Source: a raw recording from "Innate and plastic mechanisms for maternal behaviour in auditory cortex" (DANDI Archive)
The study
Virgin female mice can learn to retrieve isolated pups while co-housed with a mother and litter. The authors imaged calcium in excitatory or inhibitory auditory cortex neurons during tones, pup distress calls and altered calls, to ask how much sensitivity to calls is innate and how experience and oxytocin shape it.

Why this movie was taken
It samples inhibitory neurons in a co-housed virgin (C57BL/6) that had just begun to retrieve pups, tested every 12 hours. Calls morphed in tempo (changed interval between syllables) were played; sound times are not stored. The session name seems to list calls j1a (non-prototypical) and 71b (prototypical), but this is not spelled out. One grey panel, in vivo two-photon; a cell brightens as calcium rises with firing. The indicator is not named. About 3.9 frames per second, 58.62 s, from raw frames 537-770 of 820. A centred running mean of 5 frames (1.3 s) and slight spatial smoothing blur fast changes; fine flicker is photon noise. Motion and bleaching are uncorrected, contrast is fixed, scale is unknown, and the view may be rotated or mirrored.

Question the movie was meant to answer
Do inhibitory neurons change their calcium signal while tempo-morphed pup calls are played, and if so which cells and when?

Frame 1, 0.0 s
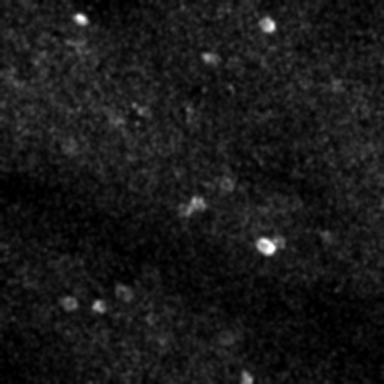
These are inhibitory neurons in the auditory cortex of a living mouse, scattered as about a dozen visible cell bodies through a felt of faintly glowing neuropil. That sparseness fits what is known of cortex, where GABA-releasing cells are roughly a fifth or less of neurons. Sound-driven excitation makes such cells spike, voltage-gated channels admit calcium, and the indicator brightens, outlasting the spikes by hundreds of milliseconds or more. Their GABA then restrains nearby pyramidal cells, shaping which call rhythms get through. The experiment asks whether changing the interval between syllables alters this inhibition in a virgin that has just begun to retrieve pups.

At this moment the cells differ widely in signal. One neuron right of centre is very bright with a slightly dimmer core, and a fainter cell touches it; several dim cells form rings, as expected when indicator fills cytoplasm but is kept out of the nucleus. Two compact somata near the upper edge are also bright, while the boxed area holds mostly weak puncta and neuropil, probably processes or out-of-focus cells. A single frame cannot separate ongoing firing from strong indicator expression or a chronically calcium-loaded cell, so this is only the reference against which rises must be judged.

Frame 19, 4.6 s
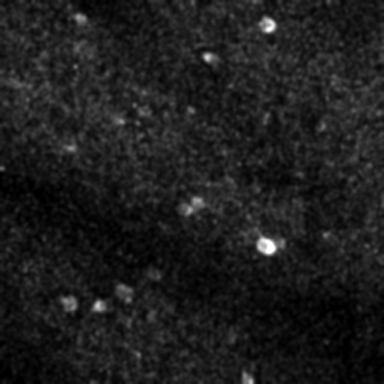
Several inhibitory neurons pass through brief calcium changes, and they do not move together. The upper-left soma loses nearly half its signal within about 1.3 s and then stays low, as expected if spiking slowed and pumps cleared the calcium. The upper-right soma goes the other way, gaining about a third by 1.3 s and losing it by 3.6 s, and the soma cut by the bottom edge follows a similar course. The upper-left decline began before the first frame and sound times are missing, so its link to a call cannot be judged.

The tissue also moves. Between about 2 and 4.5 s the cells slide sideways together by up to roughly an eighth of a soma's width and return, and the fine neuropil pattern alters with them. The later fading of the dim ring-shaped cell above the central pair may therefore be partly optical. The upper-left soma had already dimmed before this shift, so its fall is better explained by calcium.

The brightest neuron's faint partner and the lower group change little. By 4.6 s the neuropil begins to brighten across the field, probably through activity in many fine processes.

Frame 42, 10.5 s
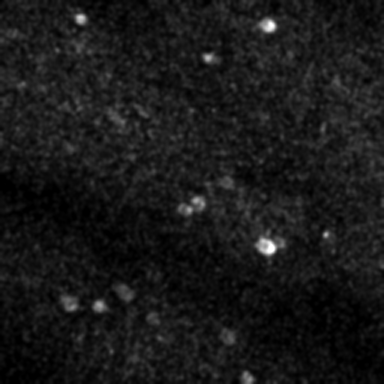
The inhibitory network shows a sustained rise in activity that the neuropil and several somata share. From about 5 to 9.5 s the upper-left neuropil stands well above its earlier level, with maxima near 6.4 and 9.2 s, and falls back by 10.5 s. In other cortex such neuropil signals reflect the pooled activity of many axons and dendrites (PMC5519560). The leftmost lower soma and the brightest neuron peak near 7 s, about 50% and 35% above their quiet levels, with the neighbouring lower soma up as well. The upper-left soma brightens again, already by half at 9.0 s. The tissue holds its place through this period, so calcium is the likelier cause.

Movement enters only at the end. From about 9.3 s the cortex shifts slightly sideways and its fine neuropil pattern changes, as expected from a depth displacement. In that second the dim cell above the central pair returns and a cell emerges near the bottom edge, which fits a new optical section. The upper-left soma had begun to rise before this, so its gain cannot all be displacement. With no sound times, none of it can be assigned to a call.

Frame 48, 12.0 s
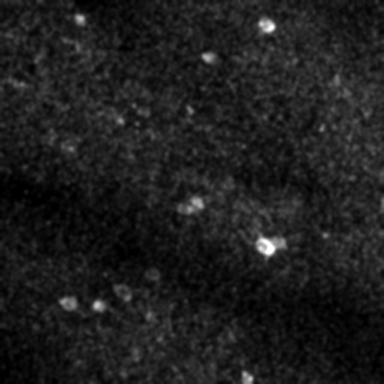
The cortex moves back to its earlier depth, and a new wave of activity starts as it arrives. The sideways offset is gone by about 11.3 s and the earlier fine neuropil pattern is restored by 12.0 s. Over that return the cell near the bottom edge and the dim cell above the central pair fade and a faint ring reappears beside the lower group, as expected when the section leaves some cells and re-enters others. The upper-left soma dims by only about a fifth.

The brightest neuron's faint partner gains about half its signal by 11.5 s, while the tissue is still settling, so calcium entry and better centring cannot be separated.

The neuropil then brightens across the right side and below the lower group by about a third between 11.3 and 12.0 s. The leftmost lower soma and the right cell of the central pair start to climb with it, while the upper-left neuropil changes much less. A regional rise shared by processes and somata points to activity rather than displacement. Sound times are missing, so it cannot yet be called a response to the calls.

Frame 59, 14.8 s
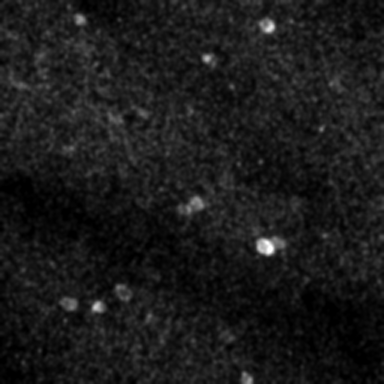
Many inhibitory neurons fire together here, the clearest shared rise so far. The neuropil on the right and below the lower group peaks at 12.0 to 12.3 s, and the somata follow within about a second. The leftmost lower soma reaches roughly 85% above its quiet level at 12.8 s and its small middle neighbour about 55% at 13.1 s. The compact cell below the upper-right soma, the right cell of the central pair and the upper-right soma gain about 30 to 50%, and the brightest neuron gains about a quarter. Most then decay over one to two seconds, as expected when spiking slows and calcium is pumped out.

The tissue keeps its place and fine pattern while this happens, so movement does not explain it. An illumination change would not either, because the upper-left soma and its surrounding neuropil stay nearly flat. The recruitment is therefore regional, strongest in the lower and right parts of the imaged cortex.

Excitatory input arriving in common, from a sound or from a change in arousal, could drive such a surge. In other recordings of this study similar neuropil surges recur every 10.2 s, as repeated playback would produce, but here the sound times are missing.

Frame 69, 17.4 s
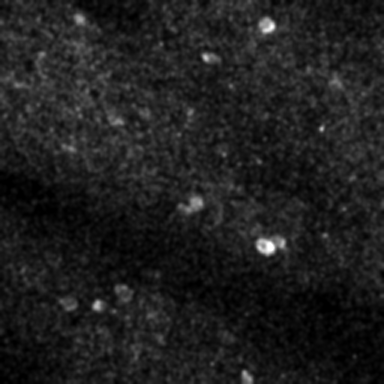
Activity dips and then rises again, this time in a different part of the cortex. Near 15.9 s the upper-right soma, the right cell of the central pair and the middle cell of the lower group all reach a low together, while the neuropil is quiet. A shared withdrawal of excitation would produce this.

From about 16.4 s the upper-left neuropil brightens by roughly a third to its level at 17.4 s, with faint processes and puncta standing out within it. The lower and right neuropil rises much less, and the leftmost lower soma, so strong in the previous surge, stays dim. Two patches of the same auditory field thus brighten at different times, as they could if they receive different inputs. The upper-right soma, the right central cell and the brightest neuron's partner recover or gain by 17.4 s, and a bright punctum on the right, probably a process cut end-on, strengthens.

The tissue does not slide and its fine pattern is kept, so these changes are more likely calcium than a new depth. With no sound times, the cause of the regional switch is unknown.

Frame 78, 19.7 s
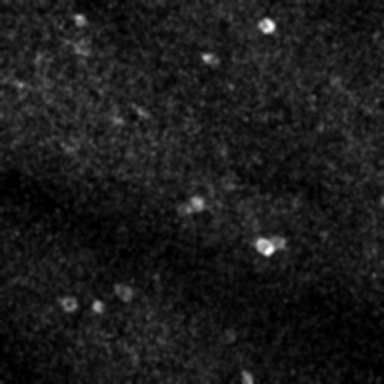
The upper-left surge subsides. The neuropil there holds until about 18.2 s and then loses nearly a fifth of its signal by 18.9 s, as expected when firing in many fine processes slows. The bright punctum on the right fades over the same period, probably as calcium leaves that process.

The brightest neuron's partner peaks near 18.2 s and then falls by about a third by 19.7 s. The right cell of the central pair peaks at the same moment and loses less. The upper-right soma instead holds its recovered level, and the leftmost lower soma brightens slightly near 18.9 s, after the neuropil has faded. A faint cell-sized patch below the upper-left soma stays visible to the end.

These unequal courses suggest that the inhibitory cells do not all follow the local neuropil. The tissue stays in place, and small differences in how complete a dim ring looks are within photon noise, so they say little about depth. The activity is modest and nothing here can be matched to a sound.

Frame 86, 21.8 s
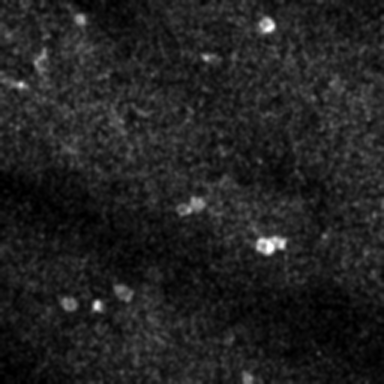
The faint partner of the brightest neuron shows a likely calcium rise in a single inhibitory cell. It nearly doubles between 19.7 and 21.0 s and then holds, keeping the same two-lobed outline beside a neighbour that changes far less. The tissue stays in place, and the partner climbs while the surrounding neuropil is still low, so neither a depth shift nor a general brightening accounts for it. A burst of spiking followed by slow clearance would.

A broad surge then begins. The neuropil on the right and below the lower group gains about a third between 20.7 and 21.8 s, and this time the upper left joins in, where a branched process and a bright segment emerge. The ring-shaped cell and the small middle cell of the lower group rise with it by roughly 40%, and the left cell of the central pair rises by about half by 21.5 s. The upper-right soma changes little.

Many inhibitory cells and processes are therefore active together, as common excitation would produce. Without sound times it cannot be said whether a call or a change in the animal's state set it off.

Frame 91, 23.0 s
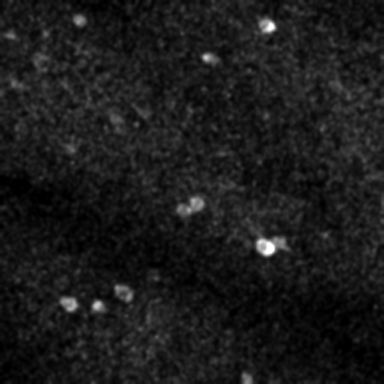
The lower inhibitory neurons reach the peak of a shared calcium rise and follow the neuropil in order. The neuropil peaks at 22.0 s, with the small middle cell and the ring-shaped cell of the lower group close to their maxima then, and the leftmost lower soma peaks at 22.8 s, about 85% above its quiet level. The brightest neuron gains up to 22.8 s as well. Slower calcium build-up or later firing in some cells would give this lag.

The pattern repeats the earlier surge, whose neuropil and leftmost soma peaked about 10 s before. Recurrence in the same cells, with their outlines unchanged and the tissue in place, is hard to obtain from movement. It would fit a stimulus given about every 10 s, although two events cannot establish a rhythm.

The brightest neuron's partner loses more than a third of its signal by 23.0 s, as calcium clearance after a burst would produce. The branched process and bright segment at the upper left fade too, and the neuropil declines across the field. The partner led this surge and leaves it early, so it probably has its own drive.

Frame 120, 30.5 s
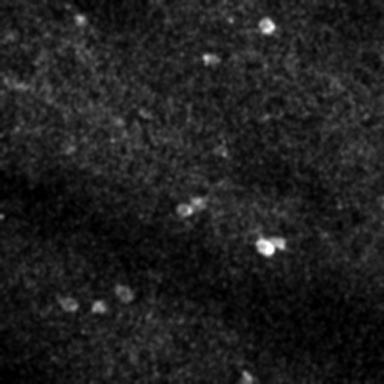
The leftmost lower inhibitory neuron ends its calcium rise, falling most of the way by 24.3 s and staying low. Its middle neighbour falls and then rises again to 25.6 s, together with a modest neuropil increase and a gain in the upper-right soma. The soma at the left edge rises by about half at the same moment and is back down within two to three seconds. This second, smaller wave again suggests shared input.

The left cell of the central pair then becomes active on its own. It climbs by about 70% between 26.4 and 27.6 s, reaches a slightly higher peak at 29.4 s and remains raised, as repeated bursts would produce. Its touching companion falls to a low near 26.6 s and does not follow, so the rise is unlikely to be optical or spread from a neighbour.

The brightest neuron's partner recovers by 25.6 s and peaks again near 29.9 s. The neuropil brightens by 30.5 s, most at the upper left. The tissue stays in place throughout, so these rises are probably calcium, arriving at different times in different cells.

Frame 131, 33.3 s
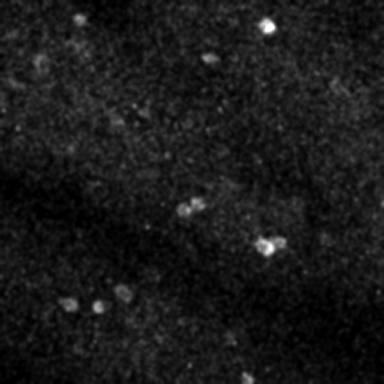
Individual inhibitory neurons now change in opposite directions, each probably following its own firing. The left cell of the central pair, active since 26 to 27 s, loses about a third of its signal between 31.5 and 32.8 s while its companion holds, as expected when bursting stops and calcium is cleared. Over the same second the upper-right soma gains nearly half, to a peak at 32.8 s. This rise comes as the neuropil is falling, so it is not a reflection of the surround. Spiking in that neuron is the simplest explanation.

The neuropil peaks near 31.0 s and then declines, most clearly at the upper left, where a faint ring, probably a soma, is brightest about a second later. The brightest neuron and its partner each lose roughly a fifth by 33.3 s. The middle cell of the lower group also dims, while the leftmost stays nearly steady.

The tissue keeps its position and fine pattern through the whole interval. The opposite courses therefore show cell-by-cell activity rather than a change of depth. With no sound times, the upper-right rise cannot be tied to a call.

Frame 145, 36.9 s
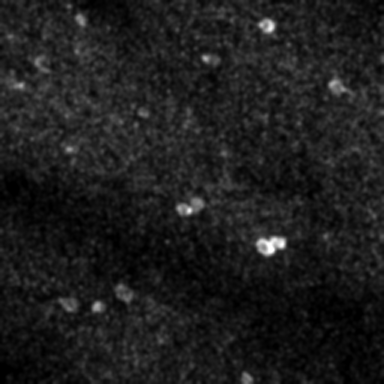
A set of inhibitory cells becomes active in turn, first the brightest neuron's partner and then cells elsewhere. The partner more than doubles between 33.8 and 35.8 s and keeps its two-lobed outline, as a strong burst and slow calcium clearance would produce. Its touching neighbour gains only about a quarter, too little to explain it.

From 34.6 s the upper-left neuropil brightens by about a third to 36.9 s. The left cell of the central pair rises by about 40%, and a neuron on the right, below the upper-right soma, emerges from the haze. Its soma and a short tapering process, probably a proximal dendrite, become distinct together by 36.9 s. Calcium filling the cell body and its dendrite would reveal both, and the surrounding tissue stays in place.

The upper-right soma falls back by almost a third by 34.8 s, ending its earlier rise, and the lower group gains only briefly. The upper-left domain and these separate cells are thus recruited while the lower cells are not, the reverse of the surges near 12 and 22 s. Whether a sound chose between them cannot be judged.

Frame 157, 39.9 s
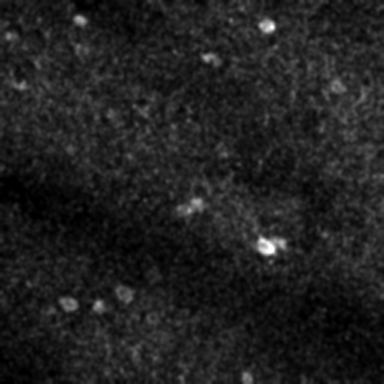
One wave of inhibitory activity decays as another begins elsewhere. The upper-left neuropil, the brightest neuron's partner and the right-hand neuron all peak near 37.1 to 37.4 s, 20 s after the upper-left neuropil's peak near 17.4 s. The partner then loses about 40% by 39.9 s and the left cell of the central pair about a third. The right-hand neuron fades by more than 40% to 38.9 s, and its tapering process drops below the haze with it, as both would when calcium is cleared and the dendrite's weaker signal is lost first.

From about 38.7 s the neuropil on the right and below the lower group gains roughly a third. The right-hand neuron brightens again and the leftmost lower soma and left-edge soma begin to climb, while the upper-left neuropil stays below its earlier peak. Wavy processes stand out at the far right.

The partner falls while this haze rises, so the two follow separate drives. The tissue does not shift, which leaves calcium as the better explanation. No sound times are available to link either wave to a call.

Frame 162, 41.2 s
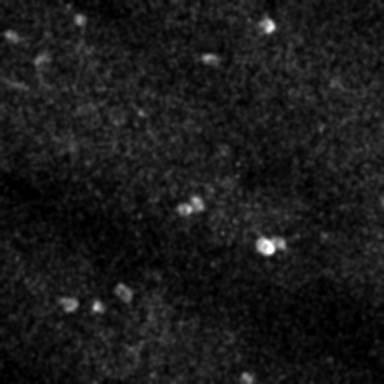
The lower inhibitory neurons fire together again. The neuropil on the right and below the lower group peaks at 40.2 s, and the leftmost lower soma follows at 40.7 s, nearly 70% above its quiet level. The left-edge soma and the right cell of the central pair peak at the same time, and the brightest neuron slightly earlier. The leftmost soma lagged the neuropil by half a second to nearly a second in the surges near 12 and 22 s too. This repeat supports a common input that reaches processes first and builds up calcium in the somata afterwards.

The surge is brief. The neuropil on the right loses about 30% of its signal within the next second, and the wavy processes there and the right-hand neuron fade with it, as expected when firing stops and calcium is pumped out. The upper-left neuropil, which led the previous wave, only declines here.

The left cell of the central pair rises afterwards, so it again keeps separate timing. The tissue stays in place, and movement is not needed to explain the recruitment. What set it off is unknown.

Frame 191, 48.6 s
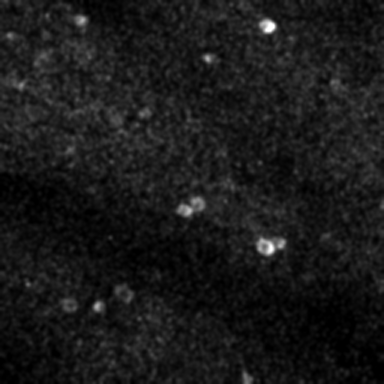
The left cell of the central pair probably fires in repeated bursts. It peaks at 42.0 s and again near 44.8 s, falling to about half between and after these peaks, and is climbing again at 48.6 s. Its ring stays in the same place with the same outline in bright and dim phases, as expected when calcium enters and is cleared. Its companion keeps a different course, so the two are not being raised and lowered together by movement, and the tissue shows no displacement over these seconds.

The cell was comparatively dim in the first 20 s, so its bursting is a change of state that has developed during the recording. Different excitatory input, or release from inhibition by other interneurons, could cause this.

The upper-right soma also has its own rise. It dips at 45.1 s and gains more than half by 47.6 s, while the neuropil stays low. The left-edge soma and the brightest neuron's partner fade to lows near 43.5 to 43.8 s, when the neuropil is quietest. The lower group gives no strong rise here. These are individual rather than shared changes, and no sound times mark them.

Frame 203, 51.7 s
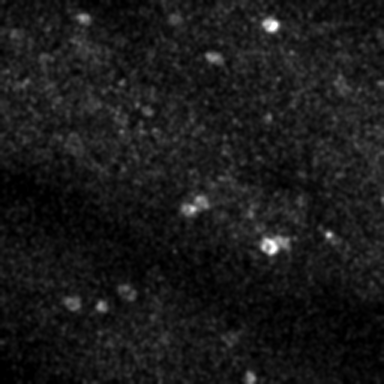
A further shared rise is followed at once by real tissue movement. The left cell of the central pair peaks at 49.4 s and the brightest neuron's partner at 49.9 s. The neuropil on the right and below the lower group then peaks at 50.2 to 50.4 s, a quarter above its level at 48.6 s, 10 s after the surge near 40.2 s. The brightest neuron gains about a fifth. The leftmost lower soma reaches its maximum at 50.9 s, again after the neuropil, though more weakly than before. The same cells in the same order suggest the same kind of common input.

From about 50.7 s all somata slide together, by about a fifth of a soma's width by 51.7 s, which firing cannot produce. From about 51.3 s the fine neuropil pattern also changes, so the cortex is moving in depth as well. The partner's blurred patch, the bright punctum to its right and the faint soma at the upper edge appear in these last frames and probably reflect the new section. The leftmost soma's rise began before the slide, so it is not explained by it.

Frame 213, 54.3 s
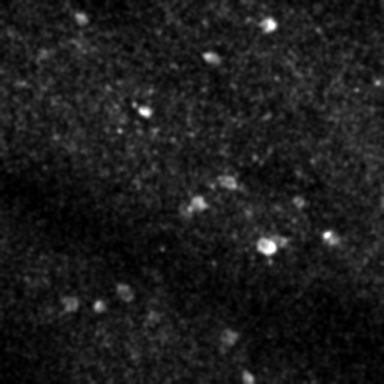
The cortex has moved to a different depth, and this largely explains the new cells that appear. The fine pattern of the neuropil, unchanged through the preceding forty seconds, is replaced between 51.7 and 52.5 s by another one scattered with bright puncta, probably cut processes. In the same second a small inhibitory cell above and to the left of the central pair triples in signal and is among the brightest objects by 53.0 s. A ring above and right of the central pair, a small ring above the brightest neuron's partner, the cell to the right of the partner and the cell near the bottom edge all emerge during the interval.

Cells favoured by the previous depth are lost in exchange, since the left cell of the central pair falls by nearly half and the partner dims. Calcium entry may add to the compact cell's signal, but with so much changing at once its rise is a weak candidate.

The neuropil's overall brightness changes little, unlike in the surges near 12, 22, 40 and 50 s. The lower group stays nearly steady, as somata that extend through both planes would.

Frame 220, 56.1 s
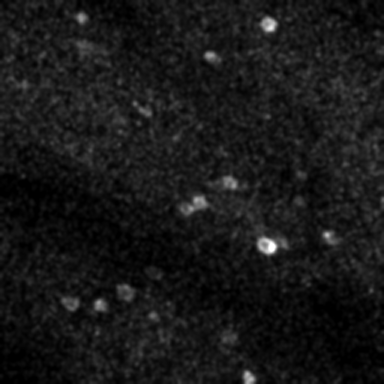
The cortex keeps moving in depth, and the cells revealed by the earlier shift leave in sequence. The compact cell above and to the left of the central pair holds until about 54.5 s and then narrows to a thin oblique streak by 56.1 s. Falling calcium should dim a soma without narrowing it to a streak, so the section probably now grazes its edge or a process. The cell near the bottom edge and the ring above the central pair are brightest near 55.0 s, the soma cut by the bottom edge near 55.3 s, and each then fades. The small ring above the brightest neuron's partner is nearly lost, and the cell to the partner's right dims by 40%.

The fine neuropil pattern moves away from that of 52 to 55 s over the same second, but it does not return to the pattern seen before 51 s. The imaging therefore settles at another depth instead of going back.

The neuropil and the upper-left soma fall a little, and no group of inhibitory cells rises in common. Calcium changes may be hidden beneath this movement, but none can be shown.

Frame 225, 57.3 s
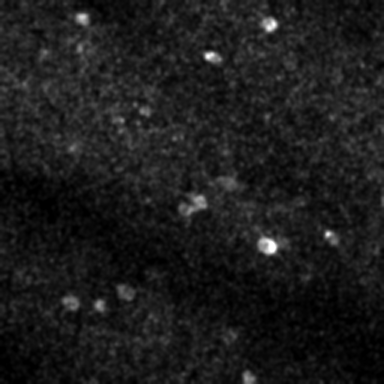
Inhibitory cells in the upper left rise together in what is probably a shared calcium response. From 56.6 s the upper-left soma gains more than half of its signal by 57.3 s, and the compact cell below the upper-right soma gains about 70% without changing place. The neuropil of the upper left brightens by about a third in the same second, with small cells and puncta within it. The neuropil on the right and below the lower group stays nearly flat, so the event is regional.

The fine tissue pattern is comparatively steady over this second, after the larger depth changes before it. Movement therefore explains the rise less well than common excitation. The upper-left surge near 37.4 s, about 20 s earlier, involved much of the same neuropil.

In another recording of this same field, made with pitch-shifted calls, the upper-left soma, the compact cell and this neuropil brighten every 10.2 s, as playback at a fixed interval would produce. That makes a sound response plausible here, but the sound times are missing. The ring above the central pair fades further, and the cell at the bottom edge dims, both probably still following depth.

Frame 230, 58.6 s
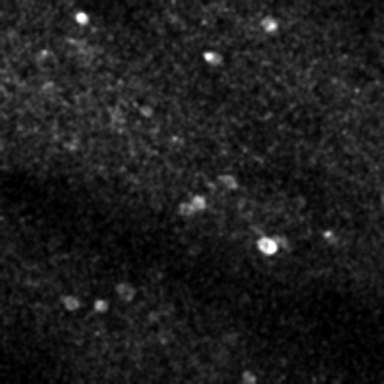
The shared rise of the upper-left inhibitory cells continues to the end. The upper-left soma keeps climbing and at 58.6 s has more than twice its signal at 56.1 s. The compact cell below the upper-right soma rises further to 57.9 s and stays high, although one end is brighter than the other. The upper-left neuropil peaks at 58.1 s and begins to decline. Continued spiking, with calcium entering faster than it is cleared, would produce the soma's delayed and larger rise. The recording stops before it decays.

Other cells take different courses. The upper-right soma loses about 15%, while the right cell of the central pair and the brightest neuron gain by about that much. The lower and right neuropil remain flat.

The tissue still drifts slightly, and small changes in the ring above the central pair and in the right-hand cell beside the brightest neuron may come from that. The drift is small beside the doubling of the upper-left soma.

Inhibitory cells in this field are therefore recruited together, in groups that differ from event to event. Whether the morphed calls do the recruiting cannot be shown without their times.

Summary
Inhibitory neurons in auditory cortex release GABA onto nearby cells, shaping which sounds drive pyramidal output. When they spike, calcium enters and the indicator brightens, then fades as calcium is cleared.

Here they are recruited in repeated, regional surges. The right and lower neuropil rises by roughly a fifth to a third near 12, 22, 40 and 50 s. Lower somata rise with it, the leftmost peaking about half a second to a second later, up to 85% above its quiet level. The upper-left neuropil has its own surges, near 6 to 9, 17, 37 and 58 s, and shares the one at 22 s. The last brings up the upper-left soma and the compact cell below the upper-right soma. Other cells keep their own timing: the brightest neuron's partner near 21 and 37 s, the left cell of the central pair from about 27 s, and the upper-right soma near 33 s.

Movement is real but limited. The tissue slid and its fine pattern changed at about 2 to 4.5 s, 9.3 to 12 s and from 51 s onward, always together. From 12 to 51 s no comparable displacement occurred. Somata also change relatively little in brightness when displaced by a few micrometres (PMC7318612). The cells that appeared at 52 to 56 s are mostly products of displacement.

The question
Inhibitory neurons do change their calcium signal during the session, often together, but the movie alone cannot tie this to the calls. In five other recordings of the study, three of them from other mice, neuropil surges recur about every 10.2 s, as expected from playback at a fixed interval. In one of these, showing this same field with pitch-shifted calls, many of these cells rise on that schedule. Here 10.2 s is also the best-fitting interval for the upper-left neuropil, but weakly, and the lower and right surges keep it less well. Some may be spontaneous or follow arousal or body movement. Nothing shows which tempo drove which cell. Sound times and several repeats per call are needed.

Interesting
The surges come from two territories, lower and right against upper left, which often rise at different times. They may receive different inputs or prefer different sounds. The separation is clear; its cause is a guess. Tone maps of the same field would test it.

Two pairs of somata appear to touch. In rodent somatosensory cortex about a fifth of nearby interneuron pairs were electrically coupled (PMC5511827). Yet in the central pair the left cell bursts while its companion does not follow, so any coupling did not make their slow calcium rise together. Paired recordings would decide.

A dark band of neuropil crosses from the left toward the lower right throughout, and in the other recording of this field too. It may be the shadow of a surface vessel, or a region with few labelled processes; I lean weakly toward the vessel. A dye in the blood and a stack to the surface would decide.

